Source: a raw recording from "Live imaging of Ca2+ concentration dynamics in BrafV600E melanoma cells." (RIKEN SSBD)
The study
The authors ask what triggers Ca2+ transients in mouse tumour cells, used as a proxy for prostaglandin E2 secretion. Besides Ca2+ movies, the collection includes whole-mouse imaging of luciferase reporters driven by different promoters in tumours.

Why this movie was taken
It is the constitutive-promoter (CAG) recording among the reporter movies. Anaesthetised mice bear subcutaneous BrafV600E melanomas expressing Akaluc luciferase; tumours are listed as parental, Ptgs1/Ptgs2 (COX-1/COX-2) double-knockout and Gnaq-knockout, day 5 after implantation. Which tumour has which genotype is not recorded. AkaLumine substrate was injected intraperitoneally before imaging, at an unknown delay. Left: reflected-light view, grey. Right: bioluminescence of the same field, black through red and yellow to white. 71 frames, one every 60 s, 0 to 70.1 min; pixel size unknown. Contrast is fixed per panel for this movie alone (gamma 0.6 left, 0.5 right). Cells are not resolved. Light depends on substrate delivery and clearance as well as reporter amount. Isolated specks are camera noise; the brightest spots saturate, and black notches or streaks to their right are camera artefacts.

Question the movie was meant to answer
How does light output from the constitutive reporter behave over time in each tumour, and does it differ between tumours?

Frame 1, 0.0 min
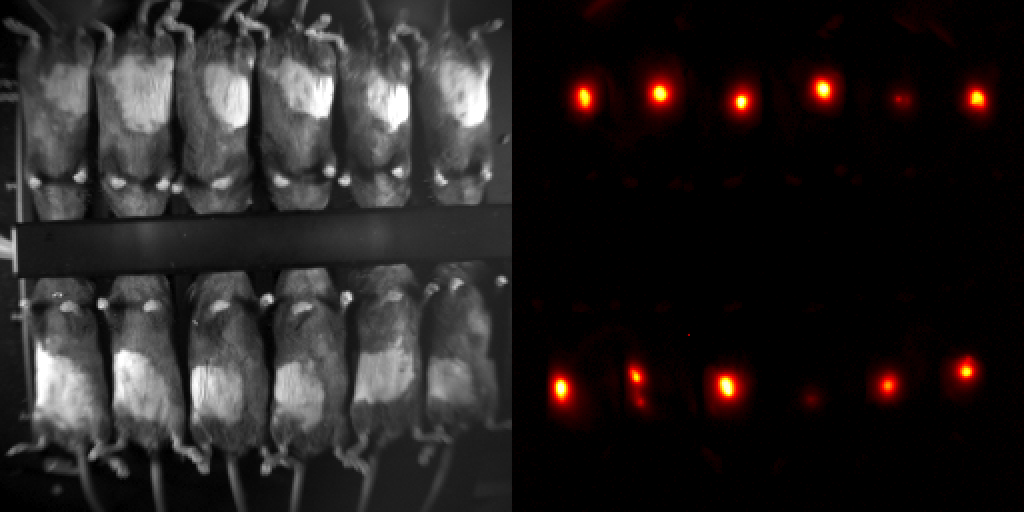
Twelve anaesthetised mice lie in two rows, heads toward a shared central bar that is probably the anaesthetic manifold, with their fur removed over the tumour sites. The melanoma cells under this skin carry BrafV600E and make Akaluc from the CAG promoter, which should stay on whatever the cell's signalling state. Akaluc oxidises AkaLumine using ATP and oxygen, emitting far-red light that crosses skin well. Output therefore reflects living reporter cells multiplied by the substrate, oxygen and ATP reaching them. In other work, Gq signalling raises Ca2+, which helps release arachidonic acid for COX-1/COX-2 to turn into prostaglandins. Deleting Gnaq or both Ptgs genes cuts that path at different points, but should not directly switch off CAG. This recording thus gives a baseline for reading regulated promoters.

Substrate has already reached the tumours: every mouse emits from its shaved region, so the rise from zero was missed. Ten tumours are bright, while one in each row is much dimmer. Fewer viable cells, weaker expression, greater depth or slower delivery could each explain that, and genotype cannot be assigned. One mouse shows two adjoining foci, probably a graft divided into two cell masses. Whether substrate supply is still rising or already falling needs later frames.

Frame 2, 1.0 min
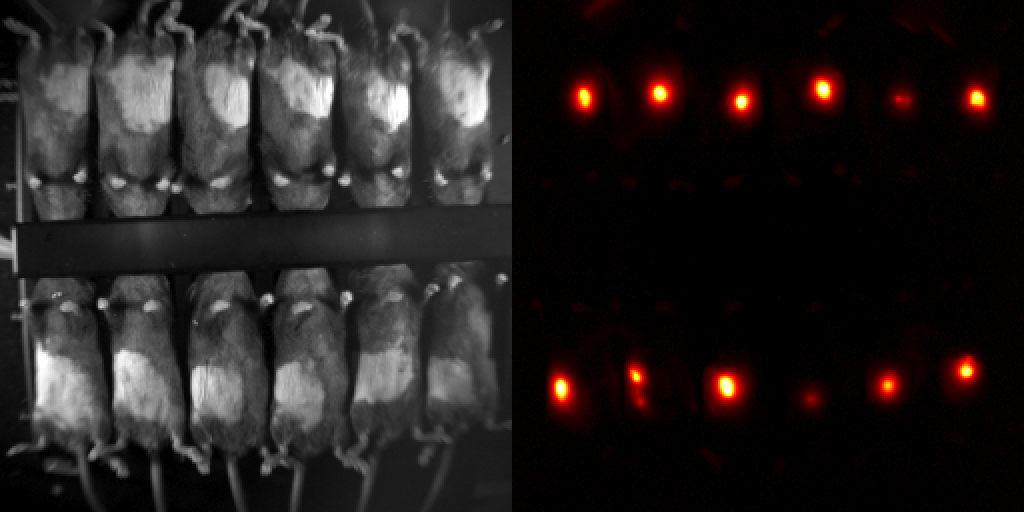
The melanomas are already brightening together: light rises in all twelve grafts within this one minute, by roughly 10–50% in the ten bright ones and proportionally more in the two dim ones. The gain differs widely between animals, smallest in the second mouse of the upper row and largest among bright grafts in the sixth of the lower row, so a shared camera drift would not produce it. AkaLumine is therefore probably still arriving from the peritoneum faster than tumour cells consume or lose it. Saturated cores make some of these gains minimum values. Both foci of the divided graft strengthen, and the grafts broadly keep their rank.

A minute is too short for the melanoma cells to divide appreciably or for CAG-driven transcription and translation to change the Akaluc pool much. Blood flow, AkaLumine supply, oxygen or ATP are the plausible fast variables. The mice have not visibly changed posture, so tumour depth and angle to the camera are probably constant.

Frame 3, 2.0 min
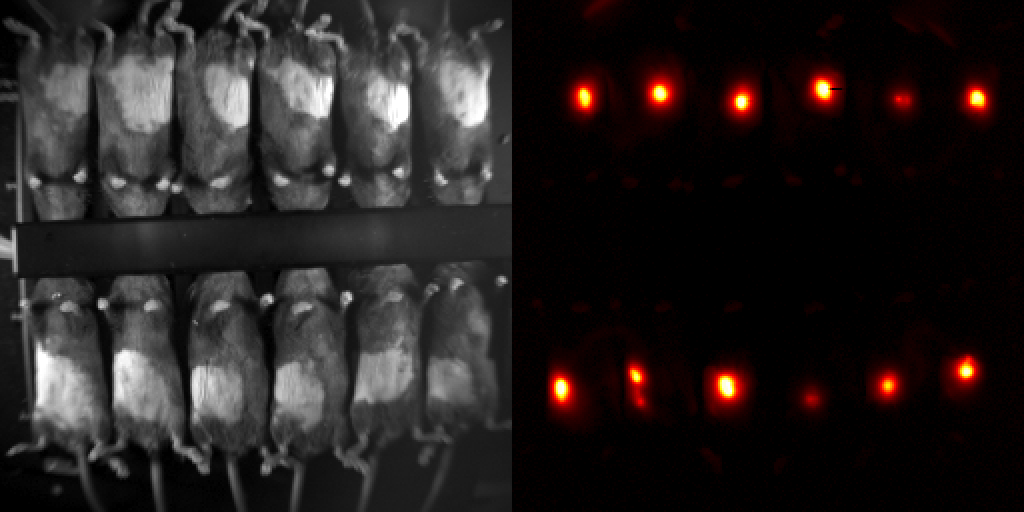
The melanomas keep brightening, all twelve again and mostly more slowly than in the minute before: bright grafts gain roughly 7–28%. In the upper row, the fourth mouse's tumour now shows a camera overload notch, and the third mouse of the lower row has a broader saturated core, so true gains there are hidden. AkaLumine is probably still moving from the peritoneum through the blood into the tumours faster than it is cleared or consumed. The slowing gain would fit either tissue substrate approaching balance with the blood or Akaluc approaching saturation.

The two dim tumours gain proportionally most, each by more than half in this minute, although they remain far below the others. They are beginning to catch up, which favours slower substrate delivery as part of their deficit. Fewer viable reporter cells, weaker expression or greater depth would scale the light down but would not by themselves delay its rise. The divided graft keeps its stronger and weaker foci, both brighter.

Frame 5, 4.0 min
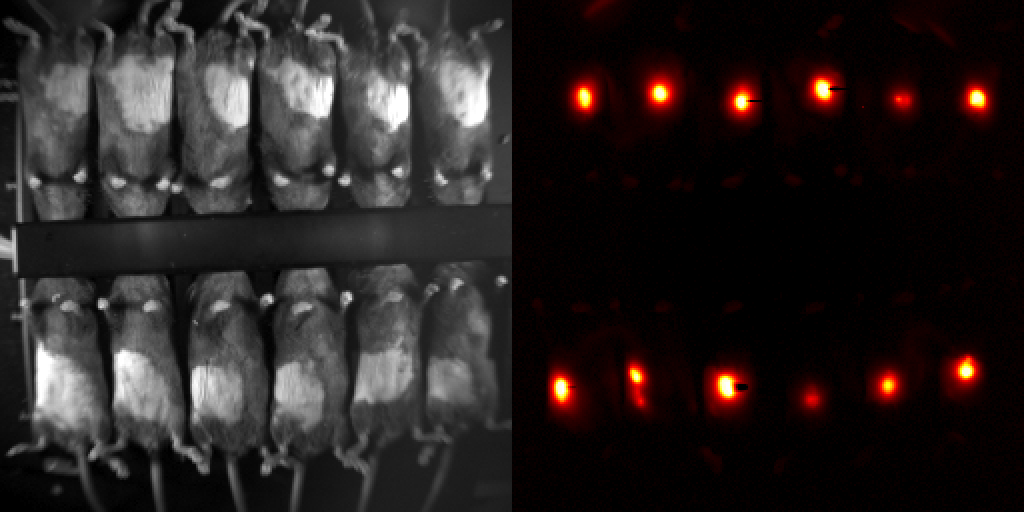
The melanomas are still raising their light output, every graft by a further 7–30% in these two minutes and the two dim ones by much more. The third mouse of the upper row crosses into camera overload by 3 min and stays there. The third mouse of the lower row follows, with a faint notch at 3 min and a full one at 4 min, although the notches do not measure by how much output climbed. Grafts in separate animals move the same way, which points to a shared cause: AkaLumine is probably still entering tumour cells faster than it is cleared or consumed. A few minutes is too short for growth or new Akaluc synthesis to explain it.

The dim tumour in the lower row roughly doubles and the one in the upper row gains about two thirds, so both narrow the proportional gap while staying dim. Late delivery therefore gains support as an explanation for them. In subcutaneous tumours given another luciferin, peaks came later soon after implantation, presumably because tumour vessels were still sparse (PMC2910476); at day 5 the same could apply here. The divided graft keeps its stronger and weaker foci.

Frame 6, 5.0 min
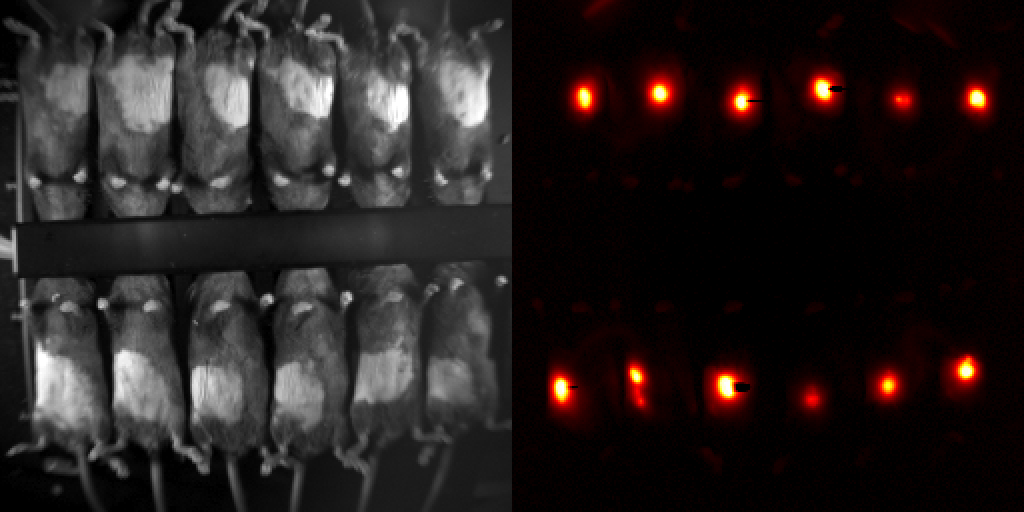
The melanomas continue to climb, now more slowly: bright grafts gain only about 2–9% in this minute, against 10–50% in the first. The first mouse of the lower row joins the overloaded tumours, its notch barely visible at 4 min and clear now, and the notches lengthen beside the third mouse of that row and the fourth of the upper row. The strongest grafts are probably nearing a balance between AkaLumine supply and loss, or nearing Akaluc saturation, while their saturated cores hide part of any remaining rise.

Wherever light still climbs, extra AkaLumine arriving from the blood probably still yields extra light, so brightness is not yet a pure readout of reporter amount. Better tumour perfusion or oxygenation could add to this, and the movie cannot separate them.

The two dim tumours each brighten by about a third, far more than the rest, while keeping their low rank. Their accumulation curve is therefore behind, not merely scaled down. The mice hold their posture, so movement does not explain the rise.

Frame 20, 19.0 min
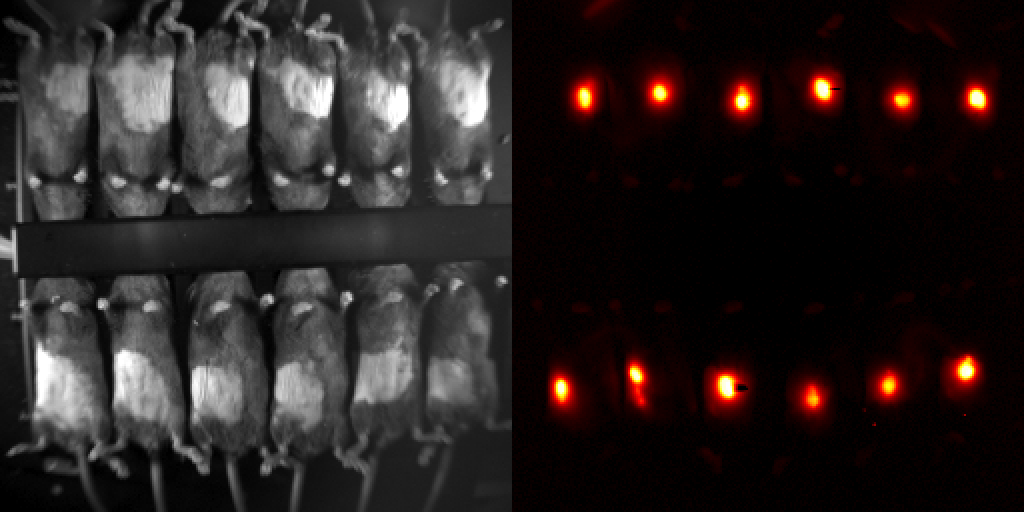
The grafts no longer move together: the earliest melanomas have passed their maximum while the two dim ones have brightened three- to fourfold. The first mouse of the lower row and the second of the upper peaked near 6–7 min and have lost about a fifth since 5 min. Most others crested between about 10 and 15 min and remain close to that level. The overload notch has gone from the first mouse of the lower row by 14 min and from the third of the upper row by 19 min, and has shrunk in the fourth of the upper row and the third of the lower. AkaLumine clearance or consumption now probably outpaces its supply to the earliest tumours, although falling oxygen or ATP could add to this.

The dim tumours have removed much of their deficit and are still edging up. Slower absorption after the intraperitoneal injection, or poorer perfusion, probably delayed them. Growth is too slow to explain this, and opposite trends rule out a shared camera drift. The remaining gap may still reflect reporter cell number or depth.

The fifth mouse of the lower row begins to swing by about half, with maxima near 11 and 16 min and minima near 14 and 19 min, without visible movement. Its breathing or tumour blood flow may vary rhythmically, but one image a minute could disguise a faster rhythm.

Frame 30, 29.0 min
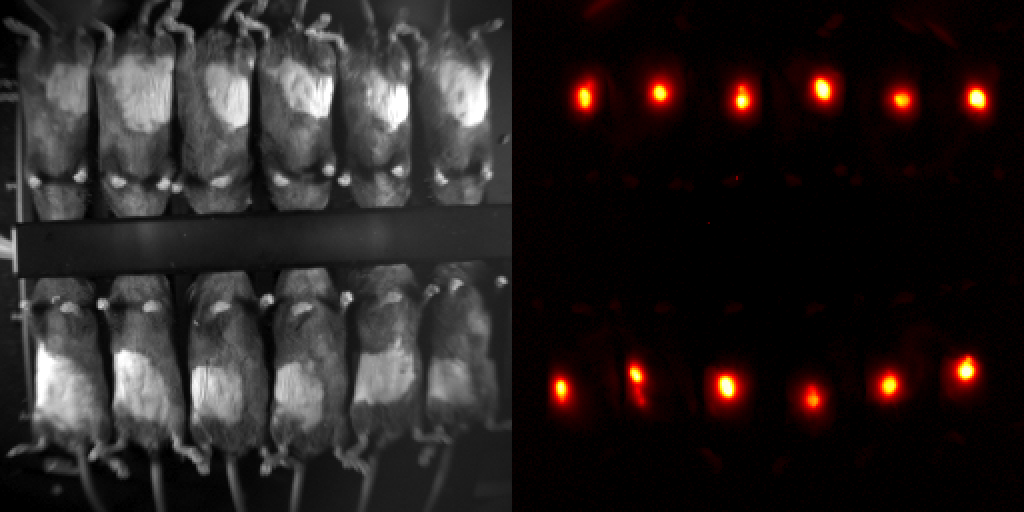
The strongest melanomas are now losing light steadily, with most bright grafts down 7–33% over ten minutes. The fourth mouse of the upper row and the third of the lower row, the last two in camera overload, left it by 24 min and stay below it, although their cores are still saturated and hide part of the fall. The first mouse of the lower row and the divided graft lose about a third and the third of the upper row about a quarter. Within the divided graft the weaker focus falls by about two fifths, mostly before 24 min. AkaLumine is probably being cleared or consumed faster than it arrives. Lower oxygen or ATP is possible, but CAG shutdown or cell loss is not needed to explain so gradual a decline.

The two late-rising grafts have stopped climbing and hold roughly level, the lower-row one still the dimmest. The fifth mouse of the lower row keeps swinging by about half, with maxima near 21 and 27 min, around a mean slightly above that of the preceding minutes. Its neighbours do not swing in step, so the cause is probably local to that animal, such as breathing or tumour blood flow. Substrate uptake and washout therefore run on different clocks in different animals, and without genotype labels this spread cannot be assigned to loss of COX or Gnaq.

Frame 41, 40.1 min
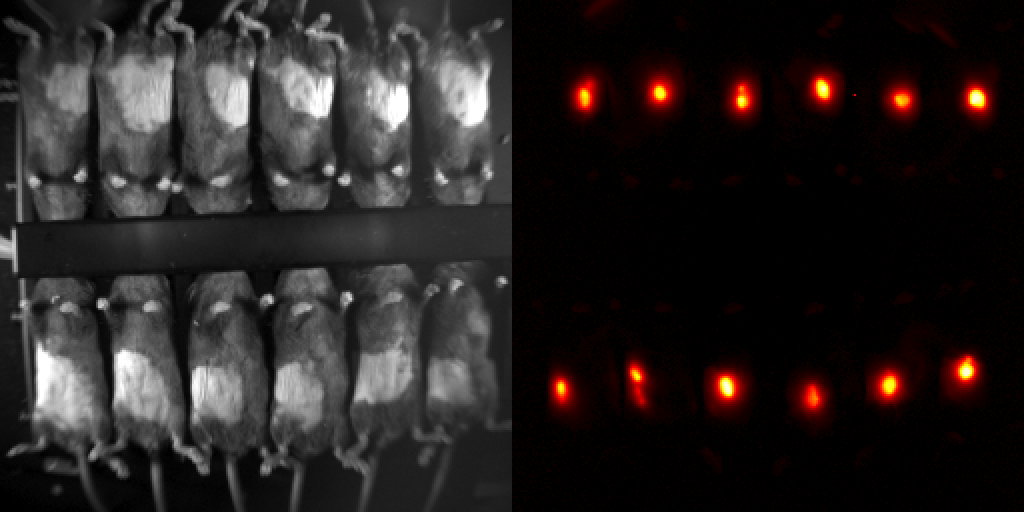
The melanomas share a washout that runs at clearly unequal speeds. Over these eleven minutes the first mouse of the lower row and the divided graft lose nearly two fifths of their light and the first, third and fourth of the upper row nearly a third, while the sixth of the upper row loses only about a tenth. The third of the lower row falls by about a quarter and keeps a smaller bright core. The two late risers drop by roughly a sixth, so they too have passed their crest. AkaLumine clearance and consumption probably still set the pace. CAG shutdown seems unlikely, because Akaluc protein already made would normally outlast so short an interval, but waning oxygen or ATP under anaesthesia remains possible.

The fifth mouse of the lower row still swings, less widely than before, around a mean that falls only slightly; its broad maximum came later than most.

The third mouse of the upper row shows a small second focus beside its main mass, more distinct as the main core dims, so at least two grafts are divided. Rank otherwise changes little, and no genotype effect can be read from it.

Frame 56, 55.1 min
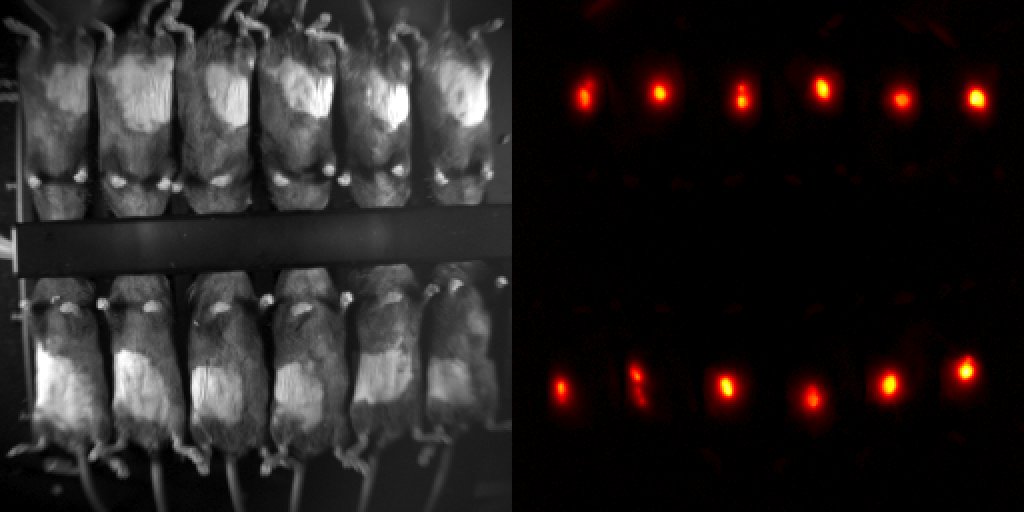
The melanomas continue their slow washout, at different rates between animals. In the lower row, the first mouse's tumour and the brighter focus of the divided graft lose most of their bright cores, while the fourth mouse's holds about the same mean and is no longer the dimmest. The first and third mice of the upper row fade by about a third. The sixth mice of both rows lose only about a fifth, and the fifth of the lower row almost nothing as its earlier swings die down. Nothing suggests an abrupt failure of blood supply.

Within the divided graft, the stronger focus loses about half its light while the weaker one loses only about a sixth, so they converge by more than an equal proportional decline would allow. The weaker mass had already fallen earlier, and now scattered light from its partner and the overlying skin may blur its true course. Local perfusion, oxygen or AkaLumine consumption may also differ between neighbouring masses, even with one bloodstream. In the third mouse of the upper row the two foci fade at more similar rates. Rank has therefore shifted through fading alone, with substrate loss still likelier than CAG shutdown.

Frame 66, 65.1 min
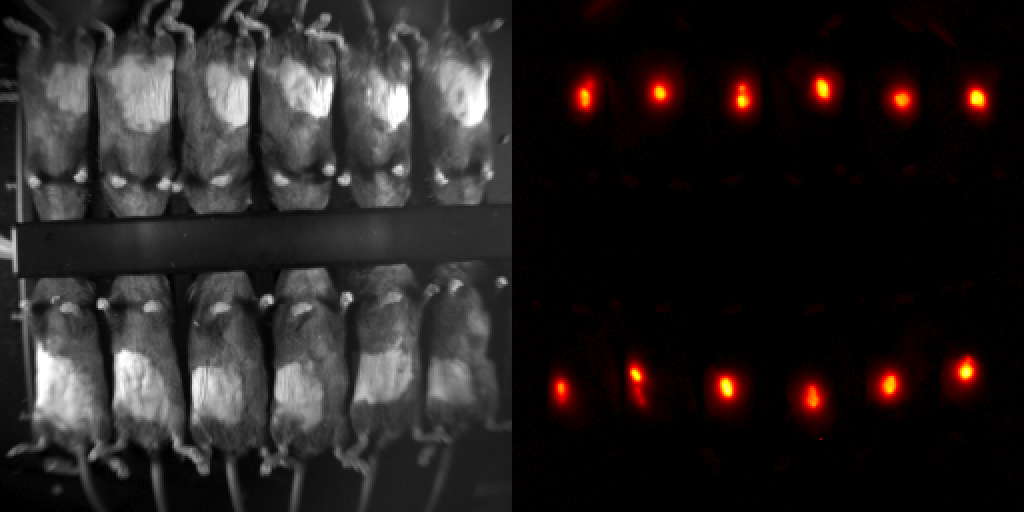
The washout reverses in several tumours at once. Output keeps slipping by about 6% in most until 60–61 min, then between 61 and 65 min the divided graft nearly doubles and the first and third mice of the upper row regain over 40%. The fourth of the upper row and the third of the lower rise by about a tenth, and the second of the upper and first of the lower by less. The sixth mice of both rows and the fifth of the lower instead keep fading, so a camera gain change cannot explain it. The rise takes several minutes, far too fast for growth or new Akaluc synthesis.

The common onset in separate animals points to shared physiology. Anaesthesia may be lightening, so that tumour blood flow recovers and brings oxygen and remaining AkaLumine; in other work with firefly luciferase, isoflurane lowered light in mice mainly through haemodynamic effects (PMC3254645). The drug used here and its dosing are not recorded, and breathing or blood flow are not measured.

Posture may contribute. Folds in the bare skin over the divided graft change by about 63 min, after its light has begun to rise, and its stronger focus gains while the weaker one does not. AkaLumine loss alone no longer describes these tumours, and the late differences still cannot be read as genotype or CAG activity.

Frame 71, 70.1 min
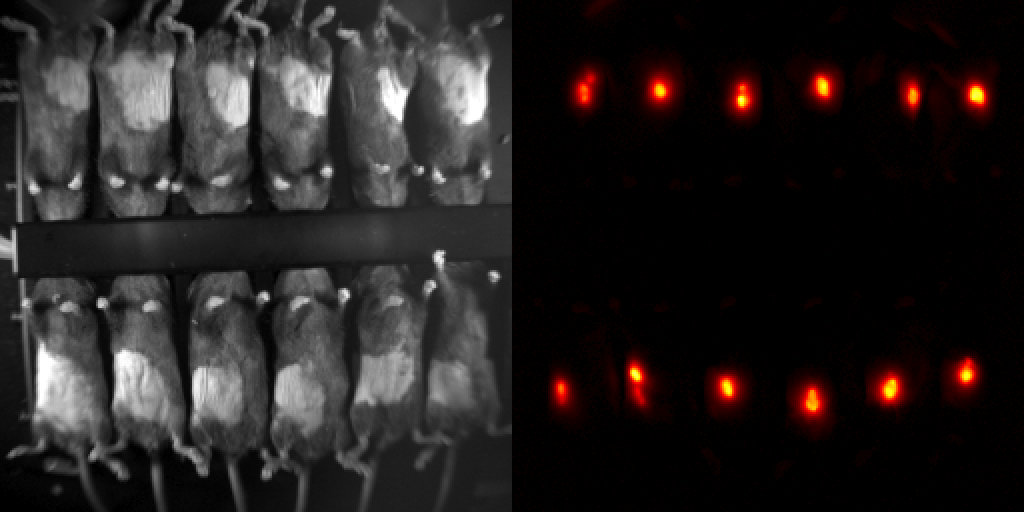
The mice begin to move, so tumour light now follows posture more than reporter or substrate. The fifth mouse of the upper row shifts its head and forelimbs at 69 min and turns its trunk by 70 min, and its tumour's emission moves and narrows with the skin patch. The sixth mouse of the lower row shifts its body by 68 min and reaches a forepaw onto the central bar at 69 min as its tumour loses about a quarter of its light. Its fourth and fifth neighbours brighten by about 60% by 69 min and nearly half by 68 min, then slip back. The lower row's third mouse loses about a quarter. Anaesthesia has probably lightened, though its dosing is not recorded.

The first mouse of the upper row brightens to 68 min, then its light nearly halves at 70 min, making two foci plain, so its graft is probably also divided. Tumour depth and angle probably explain the abrupt changes, although waking could also alter perfusion and oxygen.

Overall, CAG-Akaluc output rose, peaked at different times, faded slowly, and partly recovered in several mice from about 61 min. These curves mainly suggest AkaLumine kinetics, then altered physiology and movement; differences between tumours are real but cannot be assigned to COX or Gnaq loss.

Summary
The BrafV600E melanoma cells make Akaluc from the constitutive CAG promoter, and Akaluc uses oxygen and ATP to turn AkaLumine into far-red light. Tumour brightness therefore reports living reporter cells together with substrate supply and the tissue above them. All twelve mice emitted at 0 min, so the onset was missed. Every graft rose from the first minute, fastest at first, with four reaching camera overload. The first grafts crested at 6–7 min and most by about 15 min. Two grafts began dim, rose proportionally faster from the start and levelled only around 20 min. By 24 min none was in overload. Most then faded to 60 min, with losses from 40 to 55 min ranging from almost none to nearly half. AkaLumine absorption and clearance are the likeliest drivers. From about 61 min several tumours in separate mice rebrightened together over about four minutes, while a few kept fading; by 68–70 min some mice were visibly moving.

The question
The movie answers this partly. Constitutive output was not flat: tumours rose, reached a broad peak and mostly faded gradually until about 60 min. Tumours differed in starting brightness, time to peak and rate of fading. Compare 0, 4 and 19 min for early and delayed rises, 19 with 55 min for unequal fading, and 61 with 65 min for the recovery. The kymograph follows one delayed graft, which lost only about a fifth of its plateau by 55 min. Saturated cores hide peak heights, and the unknown injection delay prevents true time-to-peak measurements. Missing genotype labels mean no difference can be assigned to COX or Gnaq loss. Frames after about 61 min do not report simple substrate kinetics. The companion day-4 recording also shows early peaks in some mice and late rises in others, so unequal timing is not special to this session.

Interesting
1. The two initially dim grafts rose late, removing much of their deficit by 19 min. Slow peritoneal absorption or poor tumour perfusion could explain this; with another luciferin, young subcutaneous tumours also peaked later, presumably for lack of vessels (PMC2910476). I am confident of the delay but not its cause. Intravenous AkaLumine, plus a perfusion dye in the same mice, would separate them.

2. Several tumours rebrightened together from 61 min: the divided graft nearly doubled and the upper row's first and third gained over 40%. Shared timing suggests lightening anaesthesia and recovering blood flow, although skin folding may add to the divided graft. I am confident of the recovery but not its cause. Recording respiration, temperature and tumour oxygen, with an implanted substrate-independent light source, would separate physiology from tissue geometry.

3. The lower row's fifth mouse swung by about half, with maxima roughly five minutes apart from about 11 to 27 min, then steadied; the two delayed grafts fluctuated less regularly. Breathing or rhythmic blood flow could contribute, and one image a minute may disguise a faster rhythm. Faster imaging with a breathing trace would tell. The delayed lower-row graft brightens from about 64 min and shifts at 69 min, the shift probably being movement.

4. Several grafts contain separate foci: the lower row's second mouse, the upper row's third and probably its first. Cells may have been implanted or survived as distinct masses, or overlying tissue may split the light. Histology or ultrasound after imaging would test this.

